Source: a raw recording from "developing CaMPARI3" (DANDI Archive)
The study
CaMPARI is a fluorescent calcium sensor that violet light converts permanently from green to red while calcium is high. It also dims reversibly on binding calcium, opposite in sign to GCaMP. To develop CaMPARI3, the authors expressed CaMPARI1 and candidate variants in mice and compared them by two-photon imaging of living visual cortex.

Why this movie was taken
It is one of many recordings for that comparison. Mouse phpV14-2 (P60, sex unknown) expresses CaMPARI1 variant 14 after retro-orbital injection of a PHP.N-capsid virus; depth 100 µm, excitation 950 nm. It was recorded during visual stimulation, type and timing not stored; whether violet light was given in this clip is not stated. Left: fluorescence. Right: same area, fall below each pixel's 85th percentile in this clip in noise units (1 black, 13 white, gamma 1.5), so dimming looks white. The clip is the last 1,800 of 9,640 raw frames (30 Hz), 12 averaged per frame: 150 frames, 0.4 s apart, 0 to 59.6 s. Smoothed in time (0.40 s) and space; a 172 × 172 px crop of 512 × 512, enlarged 2-fold, selected using the authors' traces, not at random. No motion or bleaching correction; tissue movement, bleaching, stray light, vessel shadows and noise mottle can appear. Scale not recorded; orientation uncertain.

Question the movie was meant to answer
Does the sensor's fluorescence change during the recording, and if so where, when and for how long?

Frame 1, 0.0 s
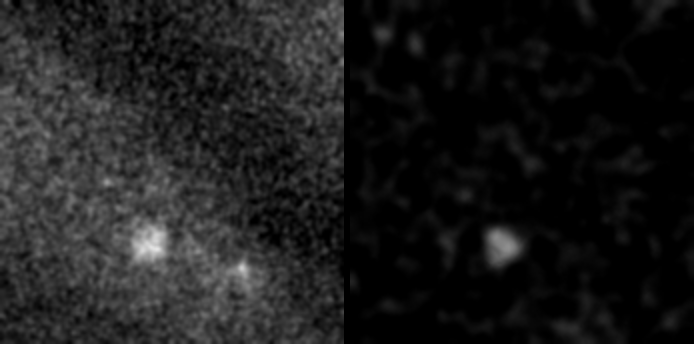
The system is a patch of superficial visual cortex in a living mouse, about 100 µm down, where scattered cells, probably neurons, express a CaMPARI1 variant delivered by virus. When a neuron fires, voltage-gated channels admit calcium, which pumps and buffers then clear. Calcium binding to the sensor's calmodulin module disturbs the chromophore and dims its fluorescence, which recovers as calcium unbinds. A dip therefore reports raised calcium, a slower, indirect trace of spiking. The recording asks whether this variant reports such changes during visual stimulation, and in which cells.

One compact, roughly soma-sized body dominates the patch, with a smaller bright spot nearby that could be a process or the edge of another cell. The diffuse glow around them probably comes from fine processes and out-of-focus tissue, and the dark diagonal band is perhaps a vessel's shadow.

The bright body is already well below its own high level for this clip, while the smaller spot and surrounding tissue show little comparable deficit. A loss confined to one cell fits calcium already raised there, and argues against a field-wide drop in light. A single frame cannot show when it began, exclude slight local movement or focus change, or link it to a stimulus.

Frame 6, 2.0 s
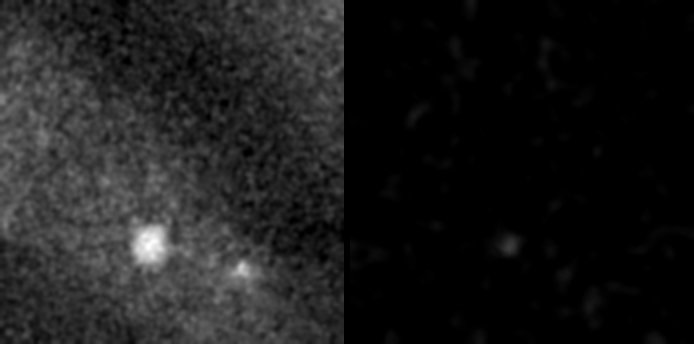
The cell is recovering from its dim state, as expected if its calcium is falling and calcium is leaving the sensor. Its deficit stays near its starting level until about 0.4 s, eases by 0.8 s, then shrinks steadily until only a faint remnant is left at 2.0 s, while the soma brightens in place. Because the fluorescence comes back, neither bleaching nor permanent photoconversion can account for the earlier dimming.

Pumps and exchangers are probably clearing calcium after firing slowed or stopped. The 1 to 2 s return combines that clearance with calcium's release from the sensor, so it need not match the true calcium decay, and this clip cannot separate the two.

The surrounding tissue and the neighbouring spot brighten too, by very roughly 7 to 10% against 20% for the soma, so part of the recovery is shared across the patch. That part could be light, focus or calcium falling in fine processes. The rest still points to a signal of the cell's own. The cell keeps its position and outline, which makes sideways movement unlikely, though a focus shift remains possible.

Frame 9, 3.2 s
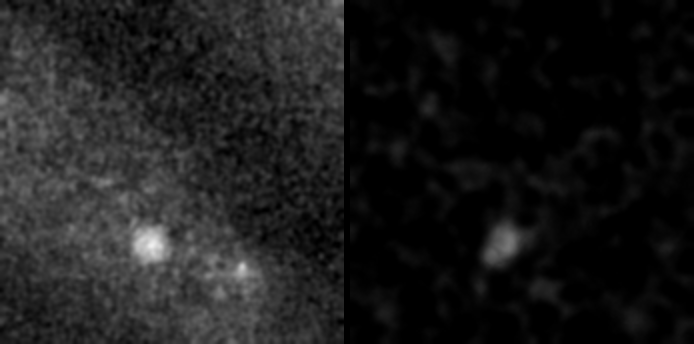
The cell is dimming again, as it would if firing resumed and calcium rebound the sensor, although about half of this small dip is shared with the tissue around it. Its deficit is still small at 2.4 s, grows by 2.8 s, and covers most of the soma at 3.2 s while the soma itself loses brightness. A build-up over about a second would suit a run of spikes summing faster than pumps can clear calcium, or slow binding by this variant; the clip cannot tell which, nor tie it to a stimulus.

The deficit appears first on one side of the soma and then fills the rest. That is probably uneven noise or a small shift rather than a calcium wave, since calcium should spread through a soma faster than this.

The soma loses roughly 14% of its signal, the surrounding tissue and the smaller spot 7 to 8% each. A small fall in light or a focus change could produce the common part, and so could calcium rising in many fine processes as the local network becomes active. The soma's loss beyond that is modest, so a calcium load in this cell is likely here but not secure.

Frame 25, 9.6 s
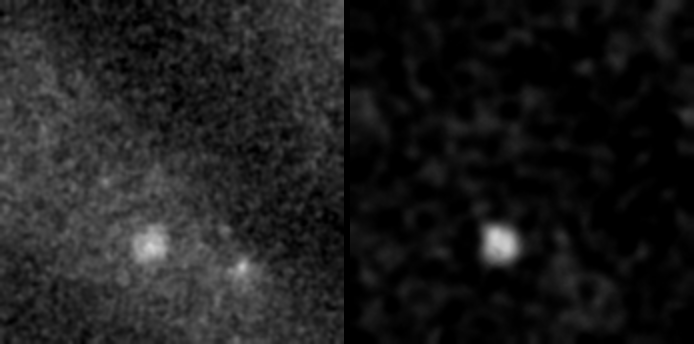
The cell dims twice more, the second time much more deeply, best read as a brief calcium load followed by a larger one. The dip at 3.2 s has only partly reversed by 4.4 s when the soma dims again, to nearly the same depth, around 5.6 s; it is close to its high level at 6.8 s. The large dimming then comes in two steps: the deficit grows between about 7.2 and 8.4 s, holds until about 9.2 s, and deepens again by 9.6 s as the soma dims in place. Each step takes about a second, so two bursts of firing, the second adding to calcium not yet cleared, suit it better than one slow rise or slow sensor binding.

The surrounding tissue dims in time with every one of these dips, by less than half the soma's proportion in the large one, and the smaller spot loses a little as well. Axons and dendrites sharing the activity could do this, as could small changes in light or focus. In mouse visual cortex imaged with other calcium indicators, such neuropil signals are coherent over at least 200 µm (PMC5519560). The soma's further loss remains a signal of its own, and its stable outline argues against sideways movement, not against a focus shift.

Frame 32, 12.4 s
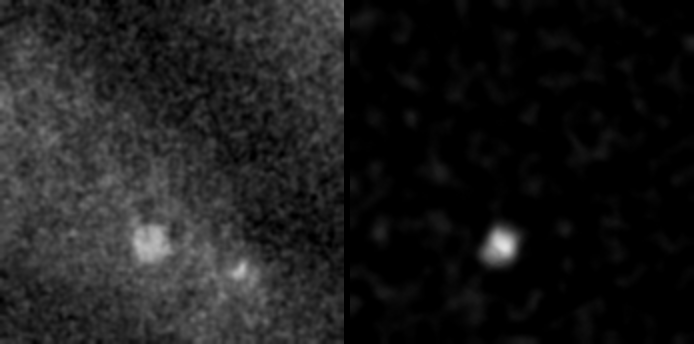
The cell holds its calcium high rather than clearing it, so its sensor stays dim for more than 2 s. The soma's deficit deepens to a peak around 10.0 s, stays strong at 10.4 s, eases slightly by 10.8 s, strengthens again by 11.6 to 12.0 s, and is only modestly weaker at 12.4 s. A plateau this long probably needs continued firing, with calcium entry roughly balancing extrusion, although slow unbinding could prolong it. The earlier 1 to 2 s recovery makes slow unbinding alone less likely.

The surrounding tissue shows the same two peaks, at about 10.0 and 11.6 s, but its second is weaker, and by 12.4 s it has regained about half of its loss while the soma keeps most of its own. A shared change in light could shape the small ease and return, but cannot hold the soma dim. Processes that clear calcium sooner than the soma would fit the same timing.

The deficit becomes uneven, weaker along one edge of the soma, and the smaller spot changes from compact to elongated. A slight tissue or focus shift probably contributes, so the unevenness need not mean a calcium gradient within the cell.

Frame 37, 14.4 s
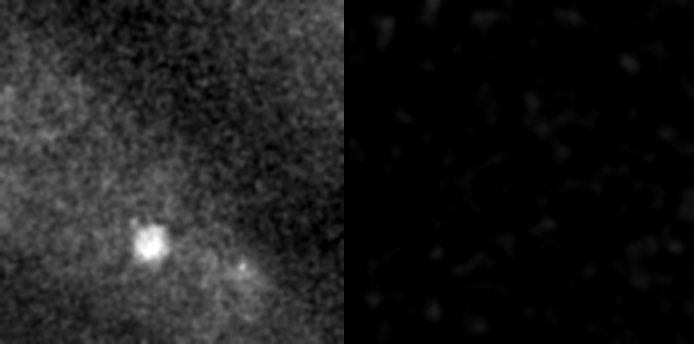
The cell now clears its calcium load, and the sensor returns to its bright, calcium-free state, ending a dimming that began around 7 s. The soma's deficit is slightly weaker at 12.8 s, about halved by 13.2 s, faint at 13.6 s and essentially gone by 14.4 s, as the soma brightens in place. Firing has probably stopped or slowed sharply, letting pumps and exchangers outrun calcium entry.

This recovery takes roughly as long as the first one, although the dimming before it lasted longer. That supports continued calcium entry, rather than slow unbinding, as what held the plateau. Full recovery again shows that little of this dip was bleaching or photoconversion.

The smaller spot becomes compact and slightly fainter while the soma brightens, so a common rise in light does not explain the recovery. A speck also appears beside the soma, so a small focus shift could still add to the change.

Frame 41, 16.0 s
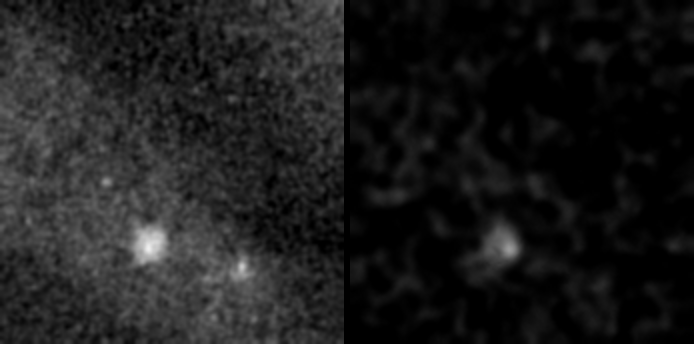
The cell dims for a further time, most likely because calcium is rising again after a short rest. The soma stays at its high level until about 15.2 s. A weak deficit appears by 15.6 s and covers the soma unevenly by 16.0 s, as its fluorescence falls. Renewed firing could load calcium this quickly; the fall takes about a second, much like each step of the previous long dimming.

Slight movement accompanies it. As the soma dims, the smaller spot becomes a little brighter and longer, a separate speck sharpens farther away, and the one touching the soma fades, as a small shift in depth would cause. The soma itself moves by only a few per cent of its width and does not spread as it dims, whereas a cell slipping out of focus should blur. Movement is therefore the weaker explanation, though not excluded.

The surrounding tissue dims as well, by roughly a third of the soma's proportion, while the smaller spot does not. A common fall in light should have dimmed that spot too, so most of the soma's loss is its own. The tissue's share could be calcium in fine processes, light or focus.

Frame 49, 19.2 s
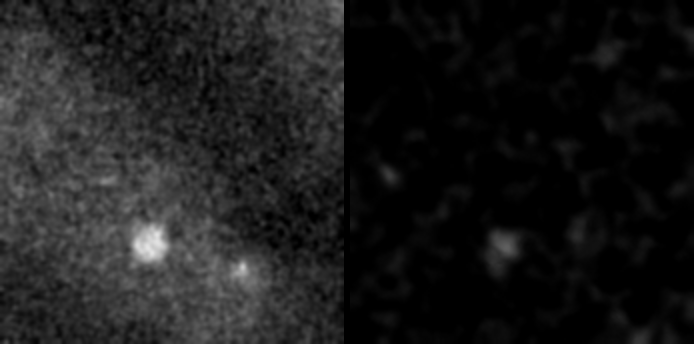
The cell recovers only partly from this dimming, which would fit calcium falling from a peak and then staying above rest. The soma's deficit peaks at 16.4 s, drops clearly by 17.2 to 17.6 s as the soma brightens, then grows a little again to about 18.4 s and is weaker but still present at 19.2 s. The two earlier large recoveries were mostly complete within about 2 s, so slow unbinding alone is a poor explanation for this shoulder; sparse continued firing, replacing some of the calcium that pumps remove, is a likelier one.

The small return near 18.4 s is matched in proportion by the surrounding tissue, so it need not be a new load in this cell: light, focus or activity in many fine processes would do. Allowing for that, the soma stays at a nearly constant partial deficit from about 17.6 to 18.8 s.

Some movement continues. The separate speck fades by 17.2 s, and a streak lies near its place at 19.2 s, so the tissue probably still shifts in depth. The soma's deficit does not follow the speck closely, which weakens a pure focus explanation. Its uneven remnant should not be read as a calcium gradient.

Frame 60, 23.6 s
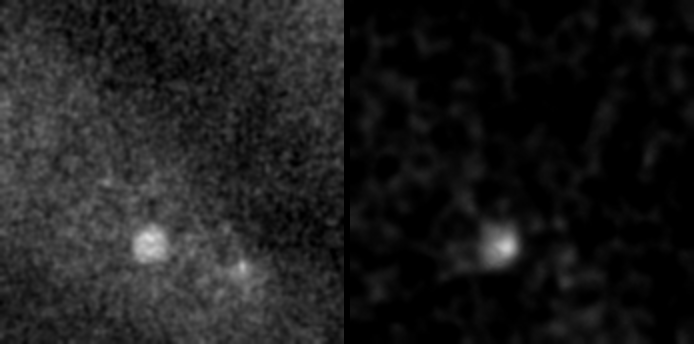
The cell briefly dims again, clears most of its residual calcium, and then probably takes up a new, larger load. Its deficit fades by 20.0 s, returns to a clear dip around 20.8 s, nearly as deep as the one at 3.2 s, then shrinks until almost nothing is left at 22.4 s. By 23.6 s the whole soma is clearly dimmer, with most of this fall taking about 0.8 s. A tight burst of spikes could admit calcium that quickly, and the sensor evidently responds within about a second, as it did in each step between 7 and 10 s.

The surrounding tissue dims at both times, more at the second. In proportion it loses a little over a third as much as the soma on each occasion, so a shared fall in light cannot explain most of either dip. Calcium in fine processes active with the cell would fit, but light or focus could add.

The smaller spot elongates by 22.8 s and is compact again at 23.6 s, so the tissue probably still shifts. That compact form resembles 19.2 s, when the soma was brighter, which modestly favours calcium over focus alone.

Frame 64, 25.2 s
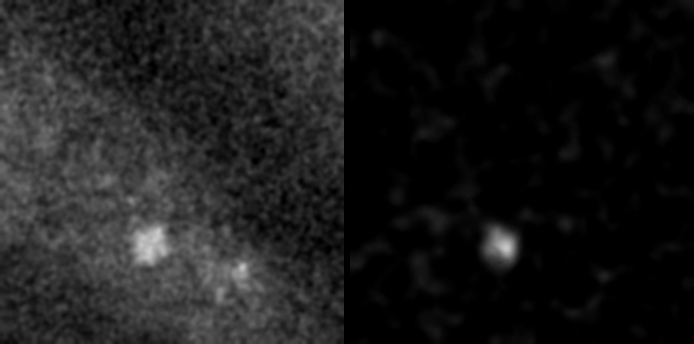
The cell's calcium probably peaks near 24.0 s and then starts to fall, but slowly enough that some firing may be continuing. The soma's deficit deepens further by 24.0 s, stays almost as strong at 24.4 s, and eases by 24.8 s. At 25.2 s it is smaller and weaker but still substantial, as the soma brightens partway. The fast load therefore peaked within about 1.2 s of the near-resting state at 22.8 s. Earlier recoveries were mostly complete in 1 to 2 s, so this incomplete one suggests that new calcium entry offsets some extrusion.

Between 23.6 and 24.0 s the smaller spot and the nearby speck keep much the same form while the soma dims, which favours calcium over focus for that step. By 24.8 to 25.2 s the speck has faded, the smaller spot has a second part and the soma's outline is more irregular, so tissue movement may contribute to the later easing. The surrounding weak deficits largely fade while the soma stays dim, again arguing against a shared light change.

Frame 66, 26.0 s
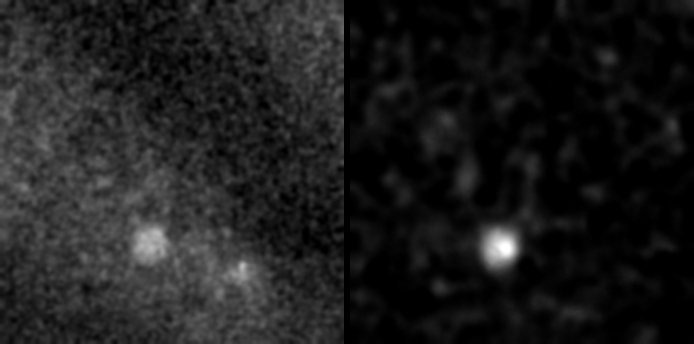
The cell dims again before its previous load has cleared, but at this point much of the change is shared with the tissue, so a new burst of spikes is only one explanation. The soma's deficit strengthens slightly at 25.6 s and sharply by 26.0 s, spreading more evenly across the cell as the soma dims in place. Calcium has in any case stayed high since the rise before 24 s, which probably needs some continued firing.

The surrounding tissue dims over the same 0.8 s by about 8% of its signal, against about 12% for the soma. The tissue had also brightened just before, so part of the easing to 25.2 s and of this return may be light, focus or widespread activity in fine processes. Scaled to the tissue, the soma is dim throughout from 24.0 s, with only a shallow easing.

The second part of the smaller spot fades and the soma's outline becomes rounder as it dims, so some movement in depth remains possible.

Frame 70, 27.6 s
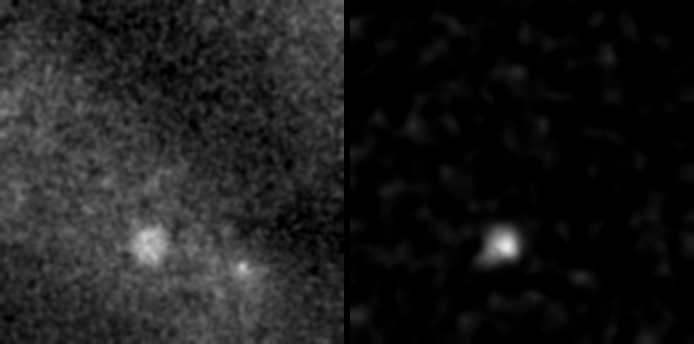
The cell's calcium probably peaks between about 26.4 and 26.8 s, giving the deepest dimming so far, then starts to fall as firing slows and extrusion overtakes entry. The soma's deficit becomes strong and nearly uniform at the peak, weakens along one edge by 27.2 s, and is clearly smaller but still substantial at 27.6 s, as the soma brightens in place. Loading thus continued for about 0.4 s beyond 26.0 s, and the cell has now stayed above rest for about 4 s. At the peak the soma has dropped further than the tissue has, which makes a second load in this cell likelier than the step to 26.0 s alone did.

The smaller spot dims and becomes more diffuse at the peak, then brightens and becomes more compact by 27.6 s. It loses about as large a share of its signal as the surrounding tissue, which also dims to 26.4 s and recovers. Light, focus or calcium in many fine processes could therefore add to the soma's fall and return, though the soma loses about twice that share. The soma's remaining lopsided deficit need not be a calcium gradient.

A weak elongated deficit near the soma fades by 27.2 s. It could be a process, but it is barely above the mottle.

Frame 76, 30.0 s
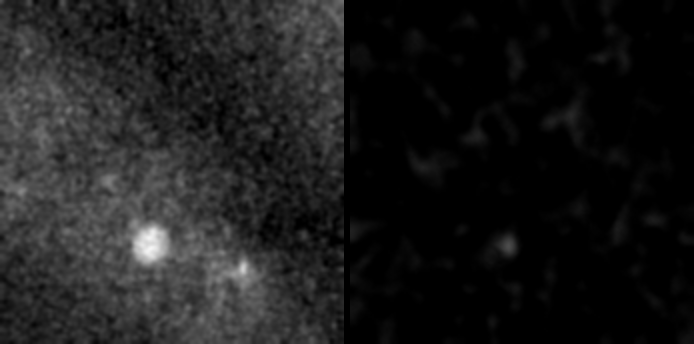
The cell clears most of its remaining calcium without a visible new load, ending about 6 s above rest. The soma's deficit drops quickly by 28.0 s and a little more by 28.4 s, barely changes to 28.8 s, then shrinks gradually to a faint remnant at 30.0 s, while the soma brightens in place. From the peak near 26.8 s this takes about 3 s, longer than the first two recoveries. Sparse firing could have slowed the tail, or the repeated bursts may have left calcium in internal stores or on buffers that release it slowly; the clip cannot separate these.

Weak deficits in the surrounding tissue rise slightly after 28.8 s while the soma keeps recovering, so a shared brightening does not explain this late phase. The smaller spot stays compact through the early, fast recovery but elongates by 29.2 s, so a focus shift could contribute to the tail. It may also explain why the last deficit sits on one side of the soma.

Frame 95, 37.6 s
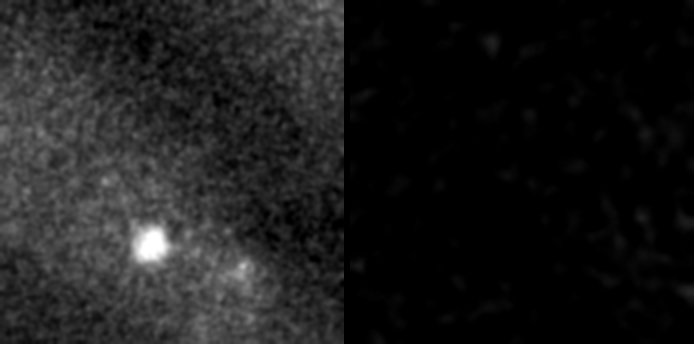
The cell completes its recovery and then rests, its calcium probably low and most of its sensor calcium-free. The last deficit in the soma is gone by about 31.2 to 31.6 s and none is seen through 37.6 s, so this is the longest quiet stretch so far, although a dip shorter than about a second could have been missed. The soma keeps brightening slowly after 31.2 s, perhaps as the last residual calcium clears, though a small focus change could do the same; its even look is partly display saturation, which could also hide small dips. A return to its high level after repeated dips shows no obvious lasting loss from bleaching or photoconversion.

Meanwhile the smaller spot changes between compact, two-part and diffuse forms, and the separate speck comes and goes, with no dimming of the soma. Small shifts in depth, if they cause these changes, therefore need not dim the cell. Calcium is the likelier cause of the large dips, though bigger movements remain possible.

The surrounding tissue is steady too over these seconds, so the quiet may extend beyond this cell.

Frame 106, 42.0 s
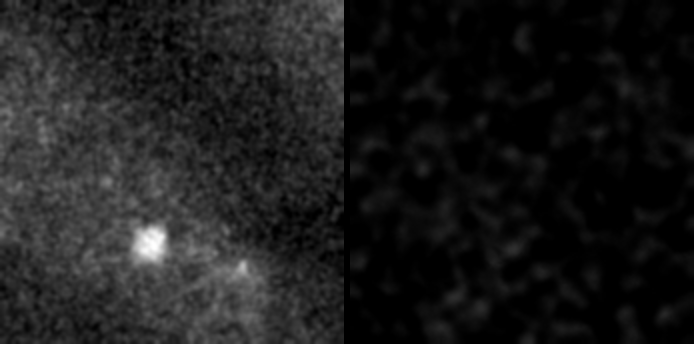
The cell stays at rest, its calcium probably still low, which extends the quiet period to about 10 s since 31.2 s. Its soma dims slightly at 39.2 s and is bright again by 41.2 s without a focused deficit, so this is within ordinary flicker. Even if visual stimulation continued through this stretch, it drove no calcium load in this cell large enough to see, although single spikes could go unreported.

At 42.0 s the soma is a little dimmer again, but now weak deficits appear across the whole patch, and the soma's does not stand out from them. A shared cause is therefore likelier than a calcium rise in this cell: slightly less light, a small focus change, or perhaps diffuse activity in fine processes. The speck and smaller spot keep their places, which argues against much sideways movement. The field-wide change does not reproduce the earlier strong, soma-centred dips, supporting a cell-specific origin for those.

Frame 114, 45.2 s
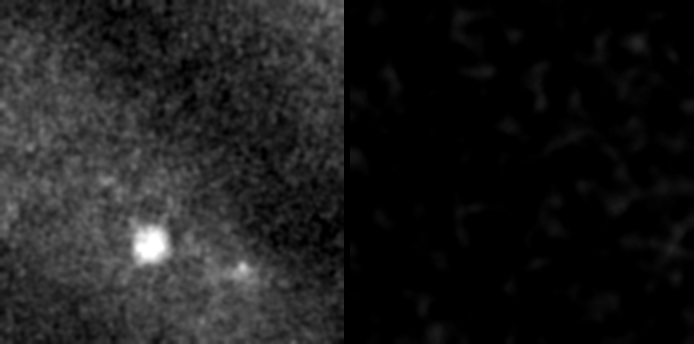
The cell remains at rest, with calcium probably low and most of its sensor calcium-free, which extends the quiet period to about 14 s. Its soma carries at most a faint deficit at 42.4 s, little stronger than those around it, then brightens by 43.2 to 43.6 s and stays bright and even through 45.2 s.

Weak deficits across the patch fade over the same second, so the soma and tissue recover together. This supports a shared cause for the slight dimming at 42.0 s, such as light or focus, though a very small calcium rise ending in the cell is not excluded. When weak deficits return in the tissue beyond the smaller spot by 44.8 s, the soma stays bright, so that later change is not shared by the cell.

A short projection at the soma's edge is clearest from 43.2 to 44.0 s. It could be the base of a process passing through focus, and is not evidence of growth.

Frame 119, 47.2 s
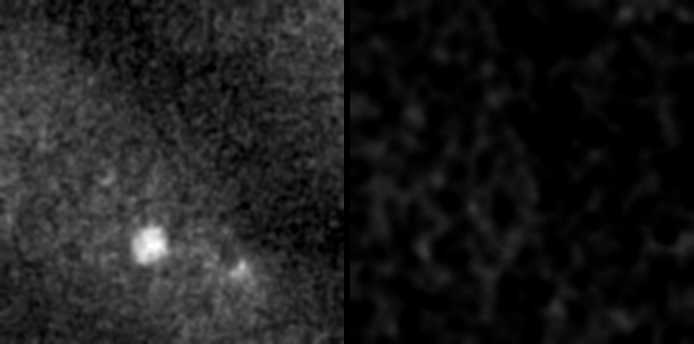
The cell rests with low calcium until about 46.4 s, extending the quiet period to roughly 15 s, and its soma then dims slightly, probably for a reason shared with the tissue around it. The soma is bright and even to 46.4 s, a touch dimmer at 46.8 s, and dimmer and less even at 47.2 s. Weak deficits spread through the tissue over the same 0.8 s, and the soma's does not stand out from them, unlike in the earlier large dips.

The deficits are sparser in the dark band, where there is less fluorescence to lose, so a slight fall in light would fit. Diffuse calcium activity in fine processes is also possible, as is the start of a small rise in this cell. A focus shift may contribute: the projection at the soma's edge fades, and the separate speck becomes a curved streak by 46.4 s. The streak appears before the soma clearly dims, however, so focus alone explains the timing less well.

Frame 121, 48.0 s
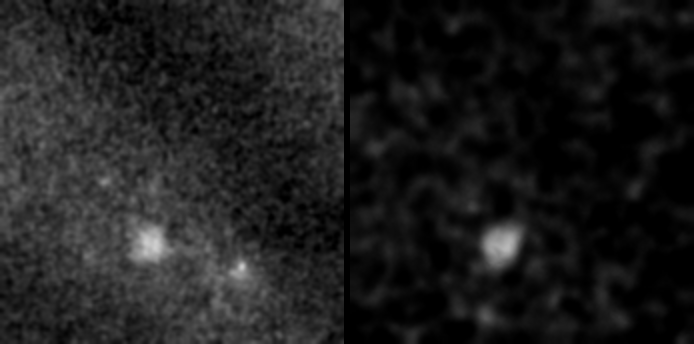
The cell probably takes up a fast new calcium load, ending about 16 s of rest, as a burst of spikes would cause by opening voltage-gated channels faster than pumps can respond. Its soma shows no distinct deficit at 47.2 s, a clear one by 47.6 s, and a stronger, more even one at 48.0 s as it dims in place. Most of the fall since 46.8 s takes little more than a second, much like the fast onset near 23 s. Because the cell starts from near rest, no leftover calcium is needed to explain it.

The surrounding tissue dims first: it has lost most of its change by 47.2 s, reaches its lowest level of the clip so far at 47.6 s and then holds, while the soma keeps falling to 48.0 s. After 47.2 s the soma loses about a quarter of its remaining signal and the tissue only about 3%, so a shared fall in light cannot explain the deep part of the dip. The tissue's earlier loss could be light, or network activity in fine processes starting just before the soma's load. The slight dimming at 47.2 s may therefore have been the start of this event.

The curved streak and smaller spot keep much the same form to 47.6 s, which favours calcium over focus for that step. The streak then shrinks to a faint speck by 48.0 s, so slight movement may add to the later dimming.

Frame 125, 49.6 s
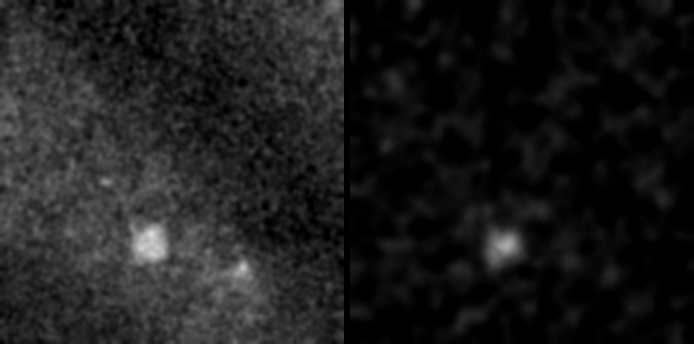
The cell's calcium probably climbs a little further, peaks around 48.4 to 48.8 s and then starts to fall as firing slows and extrusion overtakes entry. The soma's deficit strengthens slightly by 48.4 s, holds near its peak at 48.8 s, eases by 49.2 s and is clearly weaker but still substantial at 49.6 s, as the soma brightens partway in place. The peak comes roughly 1 to 1.5 s after the load began, much like the fast onset near 23 s. Both would suit a short burst, with calcium entry or sensor binding continuing briefly after most of the dimming.

The smaller spot stays compact and the separate speck keeps its place through the peak, so calcium remains likelier than focus for the dip. By 49.6 s the spot is more diffuse and the speck slightly drawn out, so movement may add to the easing and to the deficit's unevenness.

The surrounding tissue is unusually dim through this peak, about 11% below its level at 46 s against about a third for the soma, and it starts to recover slightly earlier. A shared light change therefore accounts for at most about a third of the soma's loss. Sustained activity in the surrounding axons and dendrites would also fit.

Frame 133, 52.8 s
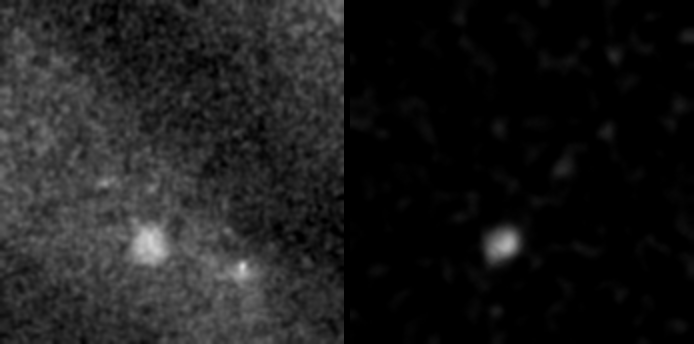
The cell probably takes up a second calcium load before clearing the first, as renewed firing would cause. Its soma's deficit eases a little more by 50.0 s, stays near that level at 50.8 s, then builds through 51.2 and 51.6 s to its deepest at 52.0 s, as the soma dims in place. By 52.8 s it is clearly weaker, so extrusion is probably overtaking entry again. The fall begun near 49 s was therefore only a partial recovery, and calcium has probably been above rest for over 5 s. Whether the stimulus set the spacing of the two loads cannot be told.

The surrounding tissue dims slightly with this load, most at about 51.6 s, but by only about 3% against nearly a fifth for the soma. It is already recovering at 52.0 s and has brightened clearly by 52.4 s, while the soma is still close to its dimmest. This argues strongly against a shared loss of light, and makes this second load the clearest signal of the cell's own.

The separate speck fades at 51.6 s and the smaller spot sharpens by 52.4 s, so a slight focus shift may add to the dip. A faint linear deficit beside the soma from 50.8 to 51.6 s could be a process, but barely exceeds the mottle.

